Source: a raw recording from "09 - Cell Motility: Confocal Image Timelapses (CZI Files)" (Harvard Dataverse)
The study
Live cells with a constitutive red reporter were imaged hourly in hydrogels (3D culture inferred) for cell tracking. There are three conditions, Control, Stiff and CondMed (inferred: untreated, gel stiffening, conditioned medium), each with three gels and three fields per gel, in four sessions. Species, cell type, gel composition, treatment timing and dose, and the meaning of hour 0 are not stated.

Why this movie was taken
It is one routine recording of the set, Stiff, gel 3, field 2, not chosen for its content. Left (grey): red reporter, maximum projection of 27 confocal planes (nominal step 5.67 µm). Right: the same signal in red over brightfield (grey, middle plane only), used by the authors to track gel drift. 10x/0.30; field 639 µm, 1.07 µm/pixel. Nine frames, 1 h apart, over 8 h, labelled hours 37-45 (file clocks suggest about 2 h later). Contrast is fixed within the movie; the brightest parts saturate. Drift in xy and focus is uncorrected: motion shared by the whole field is gel or stage drift, and brightness can change as cells enter or leave the imaged depth. Brightfield also shows objects outside that depth. Large round outlines are unidentified.

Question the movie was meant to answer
Do cells in this gel move or change shape over 8 h, once shared drift is discounted?

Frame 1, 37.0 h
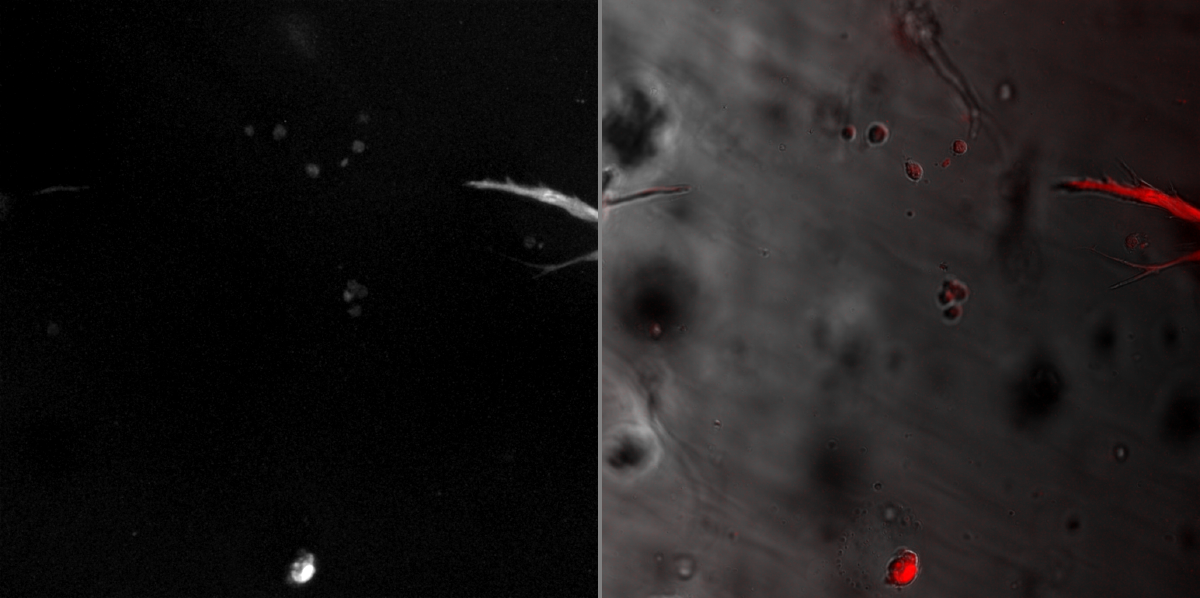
These are live cells, probably embedded in a hydrogel, each making a constitutive red reporter that fills the cell and so reports its shape rather than any signalling state. In other 3D matrices, a spread cell pushes out actin-driven protrusions, grips the matrix through integrins, and pulls its body forward with actomyosin. Where the mesh is tighter than the cell, it must also degrade or displace the polymer. Stiffening could strengthen grip or confine the cell, so the experiment asks whether cells here still move or remodel over 8 h.

At 37 h the population is mixed. One strongly reporting cell extends more than 100 µm into the field as a tapered process with fine side spikes, and a dimmer forked process lies beside it, from the same cell or a neighbour. On the opposite side a slender process reaches in from a cell mostly out of view, and a weakly reporting cell also sends out a long, branching extension. These shapes suggest that some cells have already spread into the gel. In contrast, one very bright cell is compact and lumpy, without evident protrusions, and small, dim round bodies sit singly or clustered; these may be unspread or dying cells, or fragments. A single frame cannot show whether any process is advancing, retracting or stationary.

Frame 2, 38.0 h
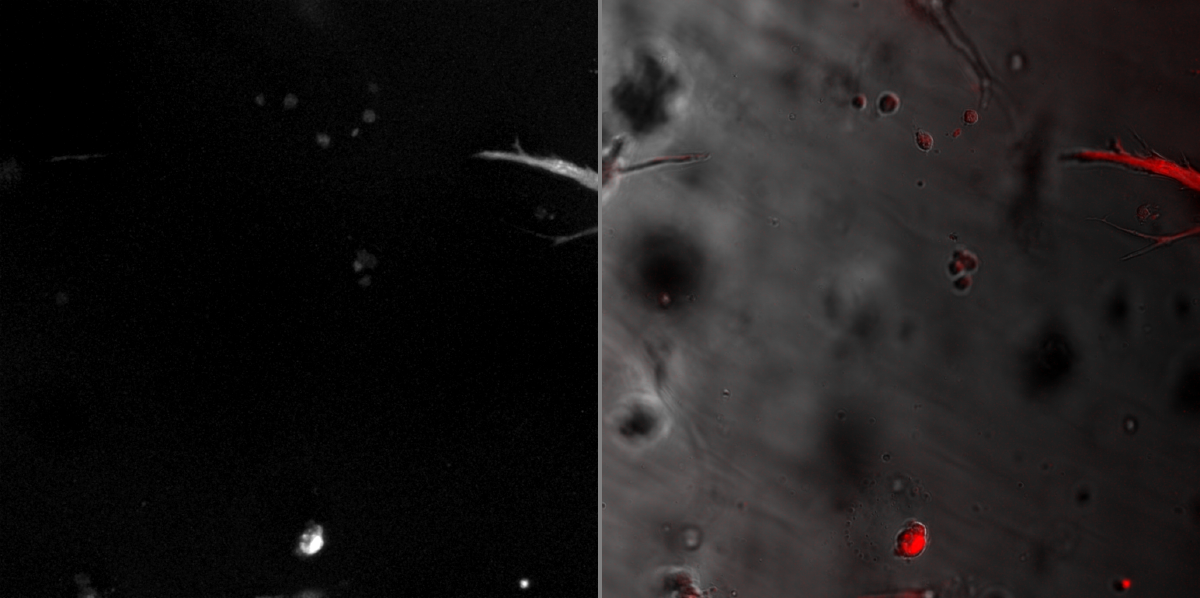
Two spread cells are remodelling their protrusions while the rest of the field stays put. The round bodies, the cluster and the compact bright cell all shift together by roughly 35 µm, so that is gel or stage drift; it also brings a small bright object, a lumpy mass and the top of an elongated reporting cell into view at the field edge.

Once that drift is discounted, the slender process reaching in from the edge has advanced about 10 µm, seen in brightfield and in the projected reporter. The bend in its shaft stays within about 1 µm of the gel, so the new length lies at the far end: the process has extended rather than the whole cell sliding forward. The tip of the strongly reporting process has hardly moved, yet a short stub on its flank, some 40-60 µm behind the tip, has grown into a forked side spike roughly 15 µm long. That is probably local actin polymerisation probing the gel without net advance. Either way, this stiffened gel still permits protrusion.

The compact cell keeps its lumpy outline, and the dim round bodies neither spread nor migrate detectably, consistent with their being inactive or dead.

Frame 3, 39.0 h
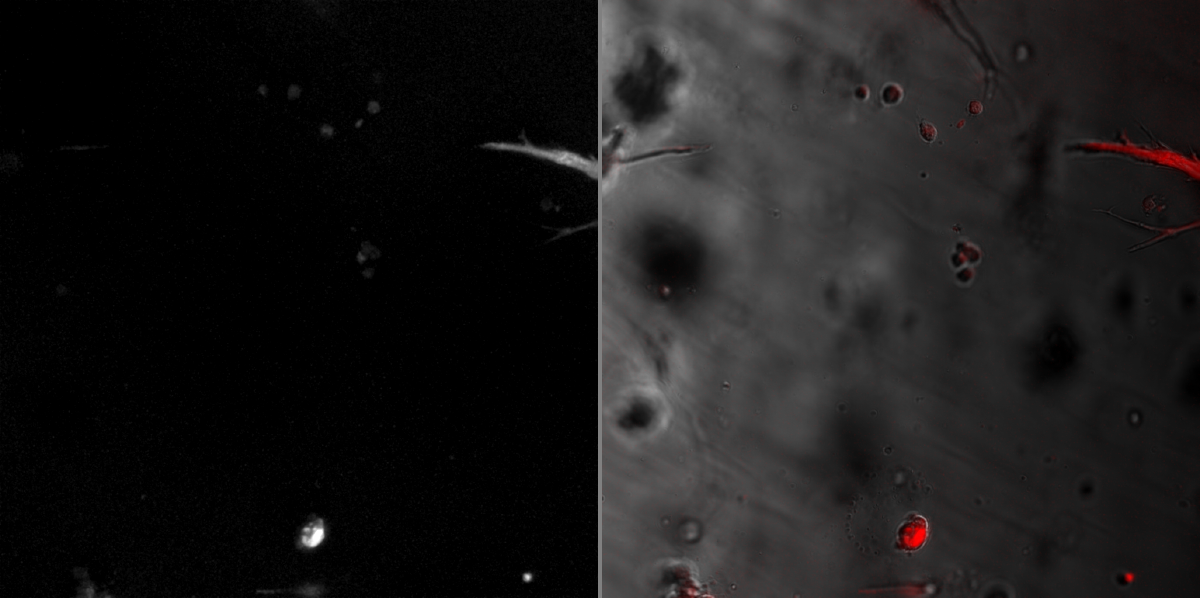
The spread cells hold their protrusions almost in place this hour. The whole gel drifts by about 10 µm, and once that is removed the slender process that advanced earlier gains no more than about 1 µm, so it has paused. A process that advances and then stalls fits intermittent protrusion, perhaps because actin assembly slows or the gel resists. The data cannot separate these.

The strongly reporting process keeps its side spike at nearly full height, so that outgrowth has lasted at least an hour. Its reporter-filled tip looks slightly shorter, as does the long branch of the dim forked process, but their brightfield outlines persist. Every reporting body has dimmed by about a fifth since 38 h while brightfield stays as sharp, and control gels dim alike over these hours. The fainter tips therefore reflect less detected signal across the recordings, not retraction or lost reporter.

More of the elongated reporting cell at the field edge below the compact cell has drifted into view, so it is not evidence of migration. The compact cell and the round bodies still neither spread nor migrate.

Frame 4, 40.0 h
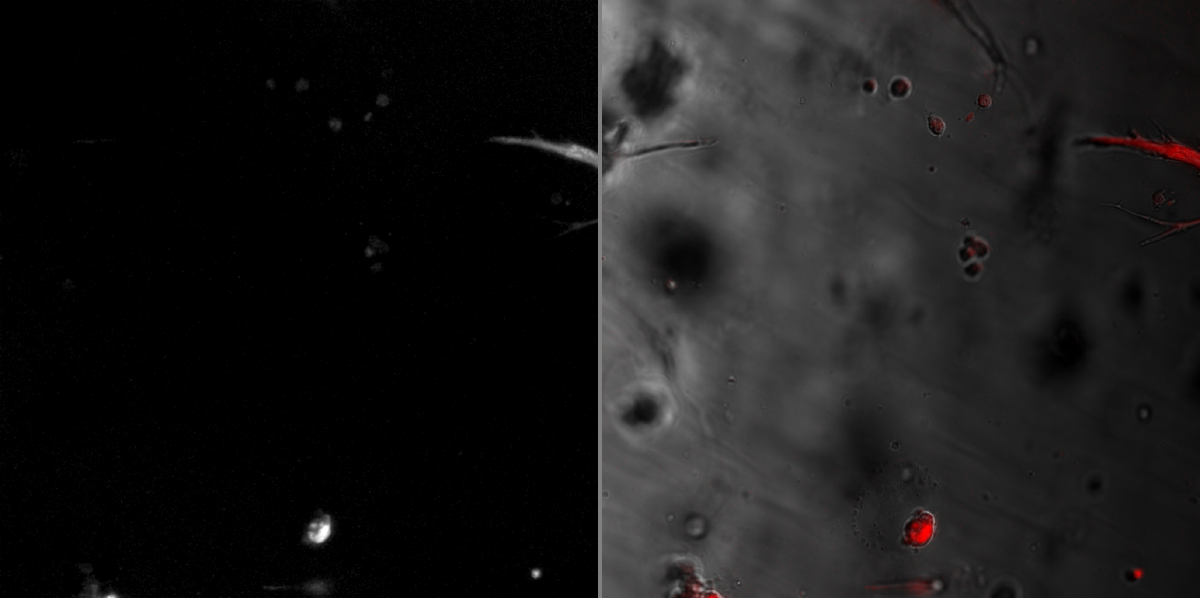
The cell with the strongly reporting process probably draws in part of its side spike this hour, while the main processes hold. A shared gel drift of about 11 µm is removed first. The tips of the slender and strongly reporting processes have then moved no more than 1-2 µm, about the limit of this comparison. The slender process has therefore kept its roughly 10 µm gain without extending or pulling back. That is probably because adhesions and the surrounding gel anchor it while actin assembly and contraction are balanced, although neither is visible here.

The forked side spike is about 3 µm shorter in brightfield and has lost more reporter than the general dimming accounts for. The longest fine spike farther back on the same flank also looks several µm shorter. Partial withdrawal of these thin protrusions, perhaps as their actin disassembles, therefore fits better than signal loss alone, although a spike tilting in depth remains possible.

The bright object within the lumpy mass at the lower edge, and more of the elongated cell below the compact cell, drift further into view. The compact cell and round bodies still show no spreading or independent movement.

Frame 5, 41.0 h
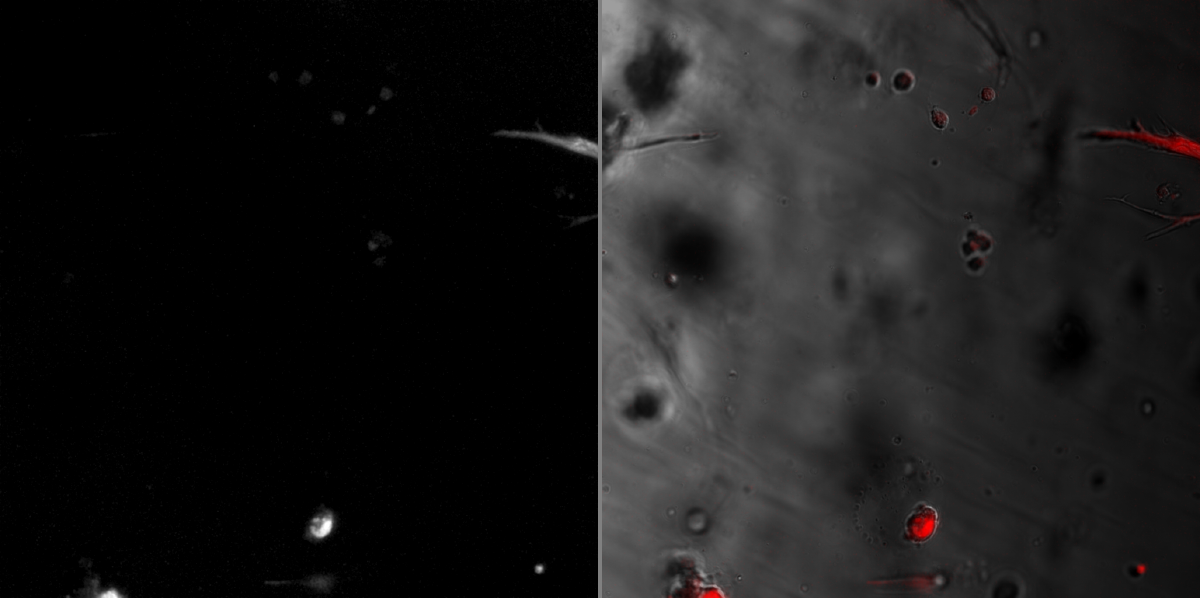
The strongly reporting cell regrows its side spike, while the spread cells hold their main extensions for a third hour. With a shared gel drift of about 7-8 µm removed, the slender process has moved about 1 µm or less at its tip, within measurement error. It has therefore neither built on nor lost its early advance, which favours a stable, anchored extension over a brief pause, although adhesions are not visible here.

The strongly reporting process differs by no more than about 2 µm at its tip, too little to call retraction. Its side spike is about 3-4 µm taller again in brightfield and more distinct in the reporter, even though every passive body has dimmed further. Signal loss cannot explain a spike that returns while signal is still falling, so withdrawal at 40 h and regrowth now are the likelier reading. Several finer spikes stand along the same flank, but the longest of them stays shortened. Small protrusions thus turn over within an hour or two on a shaft that stays put, as if the cell keeps sampling the gel without committing to advance.

The forked process keeps its overall outline, and the compact cell and round bodies still move only with the gel.

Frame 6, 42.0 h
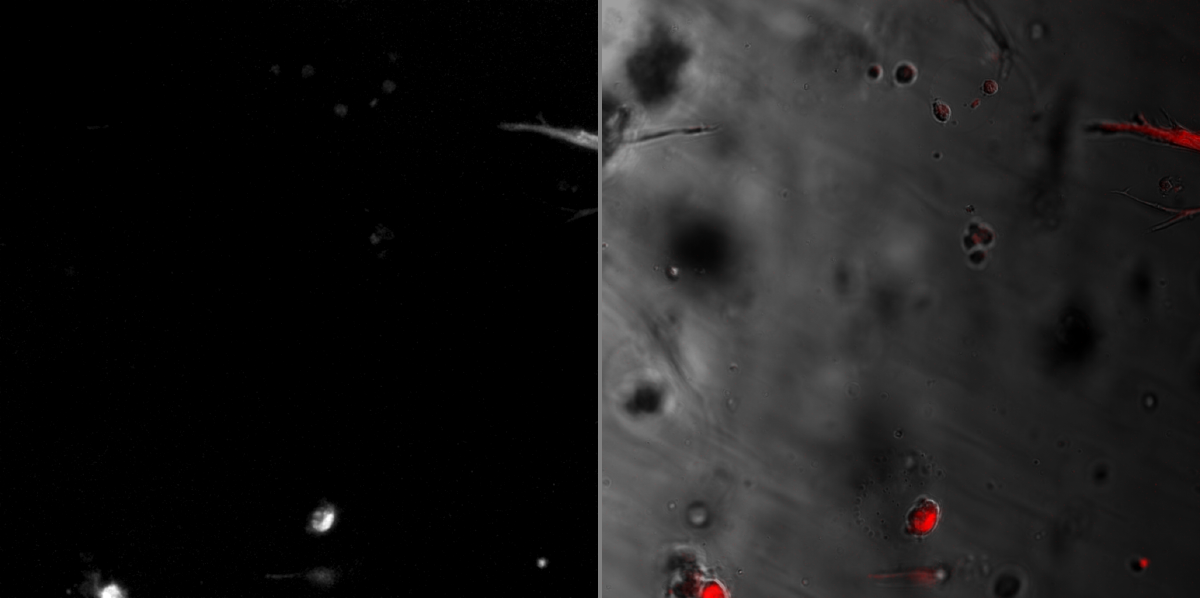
The spread cells spend a fourth hour holding their main extensions, with little clear advance or retraction. Compact cell, round bodies and cluster all shift together by about 8 µm, which is gel drift. With that removed, the slender process stays within about 2 µm at its tip and keeps its earlier gain. Its reporter fades while its brightfield outline persists, and all the passive bodies fade too, so less detected signal is a better explanation than withdrawal.

The strongly reporting process keeps its side spike and finer spikes. The base of the spike moves with the neighbouring gel to within about 0.5 µm, while the tip sits only about 1-3 µm nearer the cell body, too little to call a contraction of the whole process. The thin end of the forked process's upper branch is about 4-5 µm shorter, measured against its own side twig. That may be a small local retraction, since the twig itself remains in focus.

A reporter patch near the end of the weakly reporting cell's branching extension, faintly present since 37 h, brightens while other bodies dim. The marker could be redistributing in that cell or the patch moving in depth. The compact cell and round bodies remain passive. So far, protrusions in this gel mostly persist rather than drive migration.

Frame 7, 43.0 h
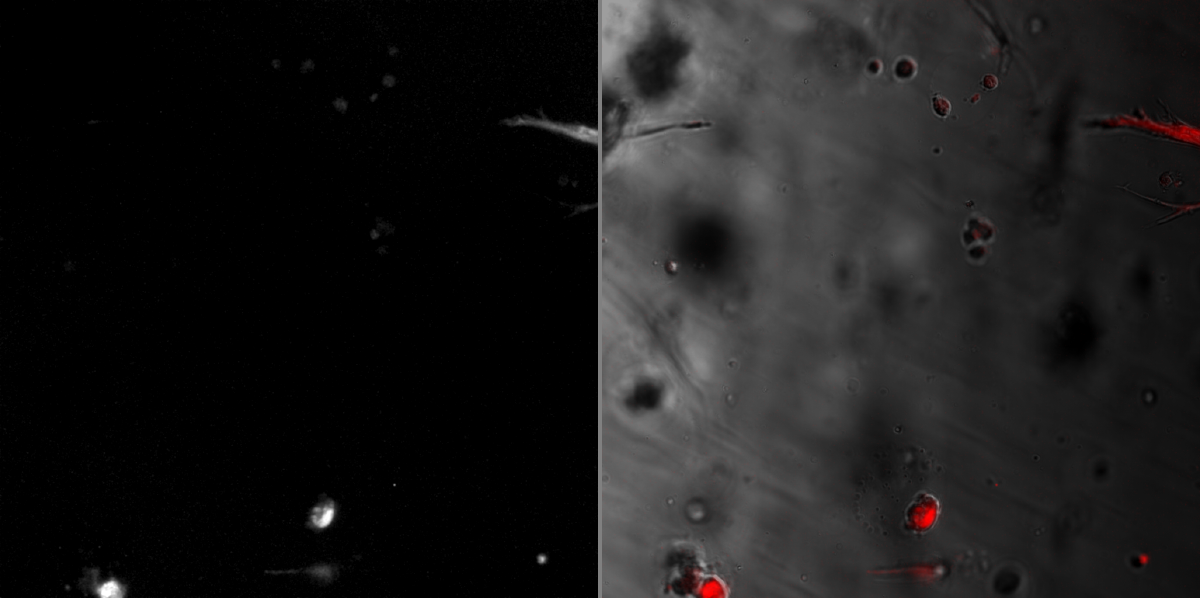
Two spread cells now change together: one process retracts and another reorganises its far end. Compact cell, round bodies and cluster shift by about 5 µm with the gel. With that removed, the slender process ends roughly 9 µm nearer its cell, and the fine tapered tip seen at 42 h is gone, while the bend in its shaft has not moved. Its reporter signal is shorter too. Retraction of the tip is the simplest reading, perhaps because distal adhesions loosened while actomyosin kept pulling, though a thin tip tilting out of focus could look similar. If real, the hold at 39-42 h was a long pause rather than stable anchorage.

The strongly reporting process keeps its brightfield tip within about 2 µm, but the reporter in its last 20 µm falls to about half, relative to passive bodies, and its filled end recedes about 4 µm. At the same hour a new bulge rises on its flank, about 20 µm tipward of the older spike, in both channels. The cell is probably moving cytoplasm out of the tip and starting a fresh protrusion behind it.

The upper branch of the forked process is another 4 µm shorter, about 8-9 µm since 41 h. Withdrawal is thus seen at several tips, though bodies and shafts stay anchored.

The compact cell and round bodies still only drift.

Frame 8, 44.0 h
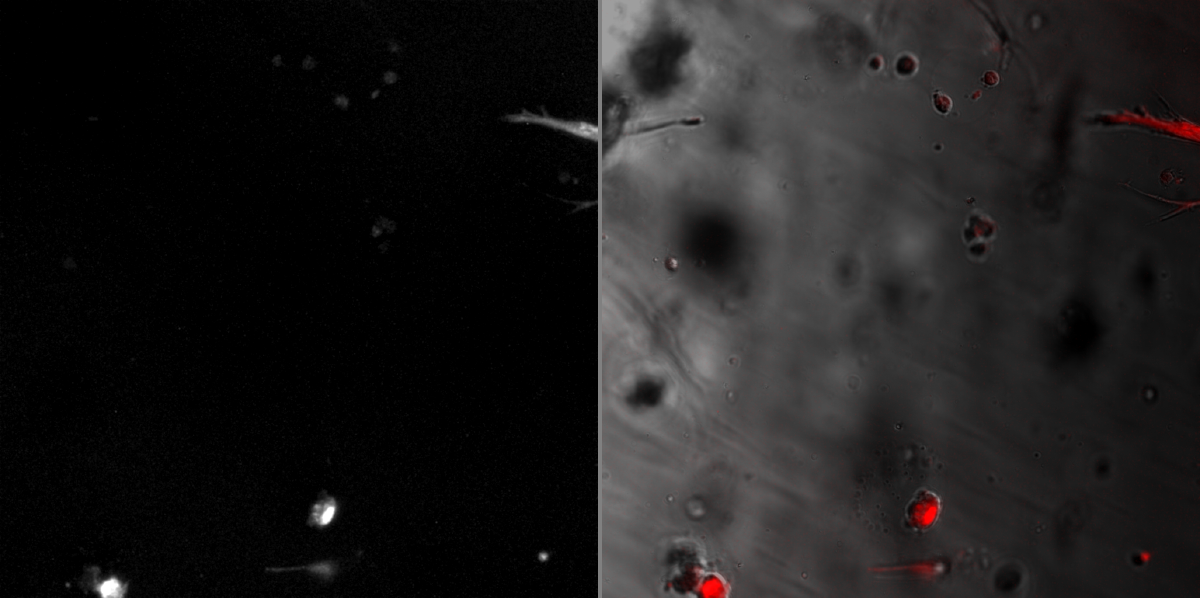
The cell with the slender process goes on withdrawing its tip. Compact cell and round bodies drift only about 3-4 µm; with that removed, the process ends roughly 10 µm nearer its cell. Over two hours it has therefore lost about 20 µm, roughly twice what it gained early on.

The thin tip beyond the thicker, darker segment has gone, leaving a blunt end. That segment and its reporter patch stay nearly in place, and the segment is now visibly thicker, about 7 µm against 4-5 µm at 41 h. So the cell is probably drawing distal membrane and cytoplasm back into the shaft after local adhesion loss or actin disassembly, rather than hauling back the whole shaft. Tilt of the tip out of the brightfield plane remains possible, but two successive losses favour retraction.

The strongly reporting process is also changing at its end. Its reporter-filled tip recedes another 2 µm and fades further relative to the passive bodies, while the bulge behind it sharpens into a second, short spike. Its brightfield tip moves only about 2 µm and the older spike shortens slightly, so this is redistribution toward a side protrusion more than collapse. The longest fine spike farther back has regrown. The forked process's upper branch stays short, although its contrast is also softening, so its loss is less certain. The compact cell and round bodies remain passive.

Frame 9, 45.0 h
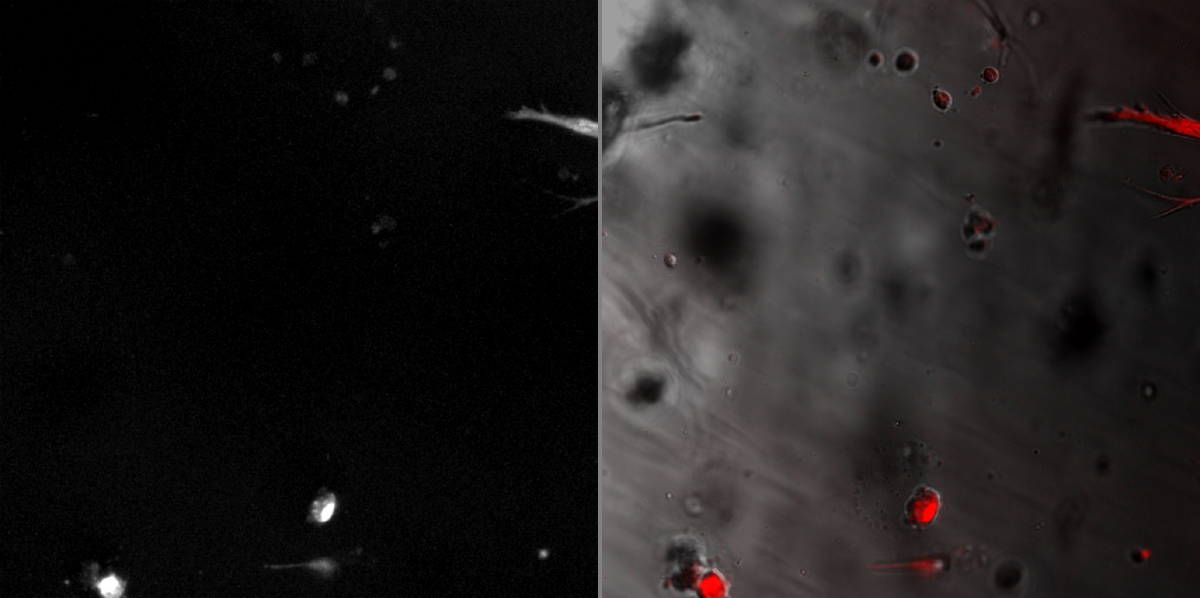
The cell with the slender process has stopped withdrawing and now holds its shortened, blunt end. The compact cell and round bodies drift only about 4 µm with the gel; with that removed, the tip stays within about 1-2 µm. The thicker distal segment remains, so the retraction of 43-44 h was probably confined to the thin tip, with contraction stopping where the shaft is better anchored. Adhesions and actomyosin are not visible here.

The strongly reporting process goes on emptying its end. Its reporter-filled tip recedes a further 2-4 µm, about 10 µm since 42 h, and its brightfield tip now lies about 4 µm back from 41 h. The second spike grows further, while the older one is down to roughly 9 µm from 15 µm. The cell thus seems to be shifting material from its old tip to a newer side protrusion. The forked process's lower branch shows more reporter, but signal is recovering in all the passive bodies and brightfield already outlined it at 44 h, so this is mainly visibility.

Over 8 h, then, spread cells in this field remodel locally: one process advances, pauses and probably withdraws, and another turns over side spikes and then reorganises its tip. No cell body visibly migrates, though the remodelling cells' bodies lie mostly out of view. This one field cannot attribute that behaviour to stiffening.

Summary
These cells, probably embedded in 3D, make a constitutive reporter that shows their shape but not their signalling state. In other matrices, actin assembly extends protrusions, adhesions hold them, and actomyosin pulls. None of this machinery is labelled here.

At 37 h some cells already had long processes, while a bright compact cell and small round bodies lacked them. By 38 h a slender process had extended about 10 µm beyond a shaft that stayed fixed in the gel. It held until 42 h, then probably withdrew about 20 µm by 44 h, ending blunt, with a thicker end segment. The strongly reporting process grew a side spike from a stub by 38 h; the spike partly withdrew at 40 h, regrew at 41 h and later shrank slowly. From 43 h the end of that process lost reporter and its filled tip receded about 10 µm, while a second spike rose behind it. The compact cell, the round bodies and the elongated cell below moved only with the gel. Protrusions remodelled, but no cell body visibly migrated.

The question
The movie answers this partly. Some cells change shape locally. The best evidence is the slender process: its tip moves back roughly 17-20 µm between 41 and 45 h whichever nearby body is used as reference, while its shaft stays in place. Its 37-38 h advance is also seen with every reference (about 7-14 µm) and in both channels. The second spike and the emptying tip of the strongly reporting process at 43-45 h are likewise seen after drift is removed.

Migration is not seen in the compact cell across all frames, or in the elongated cell from 39 to 45 h. The remodelling cells' bodies lie mostly outside the field, so their migration remains untested. Reporter brightness is a poor guide: every passive body dims until 42 h and recovers, and control gels do the same, so this is shared signal change rather than biology. Control cells recorded over the same hours also change their protrusions, so remodelling is not peculiar to the stiffened gel. Hourly sampling and few cells prevent a comparison of rates.

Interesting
1. Three tips shorten or empty at about 42-45 h: the slender process, the end of the strongly reporting process and, less certainly, the forked process's upper branch. Shafts stay anchored. Adhesion or cytoskeletal support may be weaker at the ends, and a shared cue is possible but three tips cannot show one. I am fairly confident of the first two changes, but not of the cause. Live actin and adhesion reporters and frames every few minutes, with and without myosin inhibition, would test this.

2. Bodies throughout this gel move apart by about 3% in both directions, fastest in the first hours and nearly stopping by 44 h. Fields from a second stiff gel also expand by about 3%, one mainly along a single axis, while two control gels change by 1% or less. Swelling of the stiffened gel is the likeliest reading, and it matters because swelling is itself a mechanical stimulus to embedded cells, distinct from stiffness [PMC9036035]. I am fairly confident of the expansion but not of the cause, with only two gels per condition. Beads tracked in 3D in gels without cells would test it.

3. Small particles near the compact cell lie partly along an arc some 85 µm across. They were there at 37 h and moved with the gel, so shedding during the movie is not seen. The cell may be dying, or living but confined, and the particles may be earlier fragments or debris lining a round object. My confidence is low. Viability and caspase dyes, a membrane label, and release by gel softening would distinguish these.

